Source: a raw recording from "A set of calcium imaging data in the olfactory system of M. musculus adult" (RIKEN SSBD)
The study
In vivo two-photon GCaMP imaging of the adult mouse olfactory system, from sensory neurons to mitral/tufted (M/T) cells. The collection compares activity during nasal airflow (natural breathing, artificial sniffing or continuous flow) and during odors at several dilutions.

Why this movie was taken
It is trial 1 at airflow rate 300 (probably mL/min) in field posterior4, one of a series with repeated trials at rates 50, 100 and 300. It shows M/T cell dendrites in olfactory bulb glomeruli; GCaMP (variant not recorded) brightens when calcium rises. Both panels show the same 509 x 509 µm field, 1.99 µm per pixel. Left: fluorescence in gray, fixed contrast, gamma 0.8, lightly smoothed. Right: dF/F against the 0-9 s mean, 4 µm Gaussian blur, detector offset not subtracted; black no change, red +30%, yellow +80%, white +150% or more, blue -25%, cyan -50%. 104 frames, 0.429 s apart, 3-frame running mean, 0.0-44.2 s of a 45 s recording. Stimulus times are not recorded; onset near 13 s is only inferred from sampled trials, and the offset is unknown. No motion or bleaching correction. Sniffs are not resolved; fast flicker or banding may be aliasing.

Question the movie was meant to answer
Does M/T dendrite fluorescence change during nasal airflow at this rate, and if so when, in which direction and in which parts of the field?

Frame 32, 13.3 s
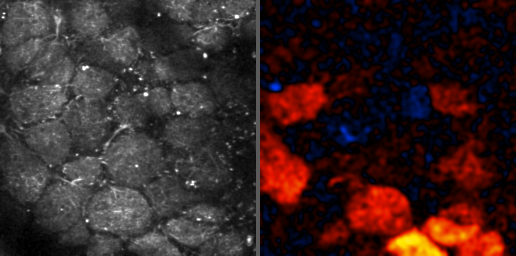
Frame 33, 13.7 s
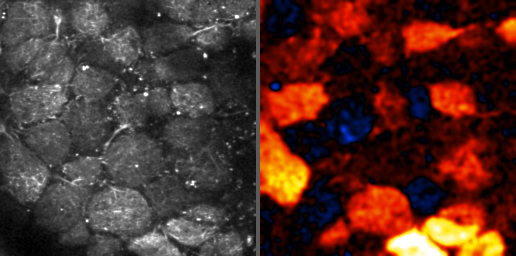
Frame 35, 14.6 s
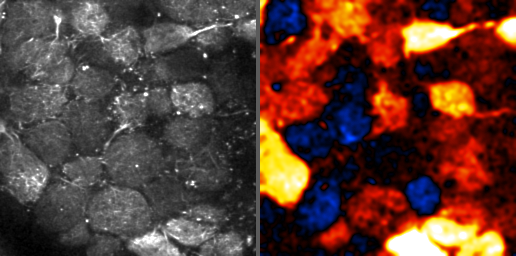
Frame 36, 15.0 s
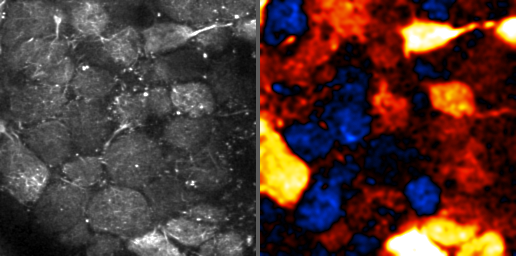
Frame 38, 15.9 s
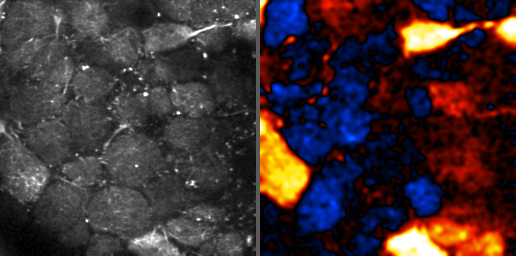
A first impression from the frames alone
Briefly excited tufts are silenced during flow, then become the most persistently active tufts for more than 10 s. Frames: both tufts jump at 13.3-13.7 s, fade within about 2 s, sit below baseline during the rest of the probable flow period, then rise slowly. The leftmost tuft peaks near +40% around 30 s. The oval starts only about 31 s and still holds near +30% at 44.2 s. The interiors fill in, not just the strands, so this is probably calcium. Earlier notes: the same order recurs in three repeats, but single trials at rates 50 and 100 keep the oval raised during flow and near baseline late. Inference: strong flow may push these units into active suppression or receptor adaptation, and the removal of flow then reveals a slow rebound, returning breathing input or a lasting gain change. An after-response that outlives the stimulus and starts about 8 s after it ends is too late for simple post-inhibitory rebound of a single cell.

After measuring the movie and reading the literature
Strong airflow silences two glomeruli, then excites them
In one field of a mouse olfactory bulb, two clusters of output-cell dendrites stay active during weak nasal airflow, but strong airflow makes them flash briefly and go quiet, and they then become active about 2 to 8 seconds after it probably ends and stay active until the recording stops.

A glomerulus collects the dendrites of mitral/tufted cells that share one receptor input. In this field, 2 of 28 glomeruli respond to nasal airflow in a way that depends sharply on its rate.

At rates 50 and 100 (3 of 3 trials opened) both jump at 13 s and stay raised while air probably flows, about +52% in the lower oval and +25% in the left glomerulus, then return to near baseline. At rate 300 (3 of 3 trials) both still jump, by 54-82%, but fall within 2-3 s to baseline or below. After the probable end of flow, near 23.5 s, the left one climbs from about 25 s to around +60%. The oval starts at 27.5-28.7 s, clears noise at 30-31 s and holds +35-46% at 38-44 s. Movement is at most half a pixel, texture persists and a neighbour stays flat, so this is best read as calcium signal.

The first reader is therefore right, with limits. Only the oval is very late. "Silenced" is strong for it: it sits 4-8% below baseline. The sequence is not unique to strong flow either: a patch at (46,58) shows it at rate 50 as well. What is special is the switch with rate in these two.

A spatial test gives one clue. In the oval, the fine pattern of the late signal matches that during flow at 100 (r 0.66) and 50 (0.68), equal to the match between the two 100 trials (0.67), but not its own onset (0.24). The left glomerulus does not support this: its late pattern matches its onset as well, and not the rate-50 response. So in 1 of 2 the late phase looks like the gentle-flow response expressed late.

The simplest reading is that strong flow overdrives these units and the response appears as that state relaxes. This is inference; input, breathing and valve were not recorded. A toy bell-shaped model captures silence and late level but misses the onset and needs slow clearance. Lateral inhibition could cause the silence, but not alone the late excitation. Generic rebound is too fast for the oval, though not clearly for the left one. Retained odour or changed breathing cannot be excluded.

Parts have precedent: non-monotonic M/T glomeruli, and receptor-neuron silencing by puffs, but only in OMP-deficient or drug-treated cells. I found no report of the whole sequence; the probable source paper was unreadable and its Fig. 1E may plot it. Imaging the sensory axons of these two glomeruli would decide the locus.

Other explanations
1. Lateral inhibition from glomeruli that only stay on at 300 (about 20%).
For: far-left is +77% in flow at 300 but +4% at 100, and decays over 25-36 s while the oval rises.
Against: the left glomerulus reaches +40% while far-left is still +38%; (150,245) is at baseline by 28 s; low-rate drive is near 0-7% late, so lifting inhibition from it cannot alone give +35-45%. May explain the silence.

2. Post-inhibitory rebound or release of tonic drive (about 12%).
For: many suppressed glomeruli rebound at offset at every rate; the left one starts within about 2 s, close to these.
Against: the oval is later and barely suppressed; depth of suppression does not predict the late level in the rebound direction (during v late r -0.23, during v 26-32 s r +0.16, 28 glomeruli).

3. Odour contaminant or odorised flow retained in mucus or tubing (about 12%; overlaps the best explanation).
For: slow course; oval pattern like the low-rate one.
Against: strongly driven glomeruli decline normally. Not testable here.

4. Returning breath, sniffing or brain state (about 8%).
For: no respiration trace.
Against: few glomeruli differ late between rates, alike in three trials; (168,198) and (105,246) behave alike at all rates.

5. Drift, bleaching or display artefact (under 3%): rejected by checks.

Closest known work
NEAREST: PMC11908152 (opened in passages): M/T glomeruli in awake mice, odour concentrations. Same: nearly half increase then decrease with intensity. Differs: odour, explained by inhibition; words offset/rebound returned no delayed after-response. Left as new: the late, persistent excitation after the silenced stimulus, in 2 glomeruli.
PMC7198493 (opened in passages): receptor neurons. Same: mechanical puffs give a burst then silence through the stimulus in OMP knockouts; in heterozygotes with a PDE inhibitor firing falls and recovery is delayed tens of seconds. Against my reading: untreated wild-type and heterozygous cells sustain firing, also under strong puffs; recovery, not overshoot, is described.
PMC8059884 (passages): glutamate input to M/T glomeruli shows transient, suppressed and slow-decay responses; M/T suppression usually mirrors input. Differs: odours, 2-4 s, no late rise in passages read.
PMC3027679 (passages): rat; flow rate reshapes M/T spiking and airflow alone alters bulb activity. Differs: no glomerular imaging or delayed after-response in passages read.
PMC3610170 (passages): apparent odour-offset responses follow sniff bursts in awake mice; a caution.
PMC5960692 (passages): fly glomeruli with off and prolonged responses after 10 s odour; no intensity switch in passages read.
PMC6397952 (passages): M/T cells preferring concentration increase or decrease, sniff time scale.
PMC4585128 (passages): 30 s odour reduces later responses for minutes; opposite sign.
PMC8369031, PMC7335155 (passages), PMC9352350 (one passage): background only.

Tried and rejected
Motion, duplicate frames, saturation; focus change and specks; neighbour crosstalk: rim and core equal. Carry-over: absolute baselines do not climb across 300 trials (0.261, 0.260, 0.268; order and interval unknown). Generic rebound: no matching relation across glomeruli. Pre-stimulus null: 0 pixels in the 300 trials; 93 in one 100 trial, where the rule itself gave 106, so those 106 are noise. Clearance at the low-rate speed: too fast. Pattern match as a general rule: holds in the oval, fails in the left glomerulus. Low-rate ripples not interpreted: possible sniff aliasing.

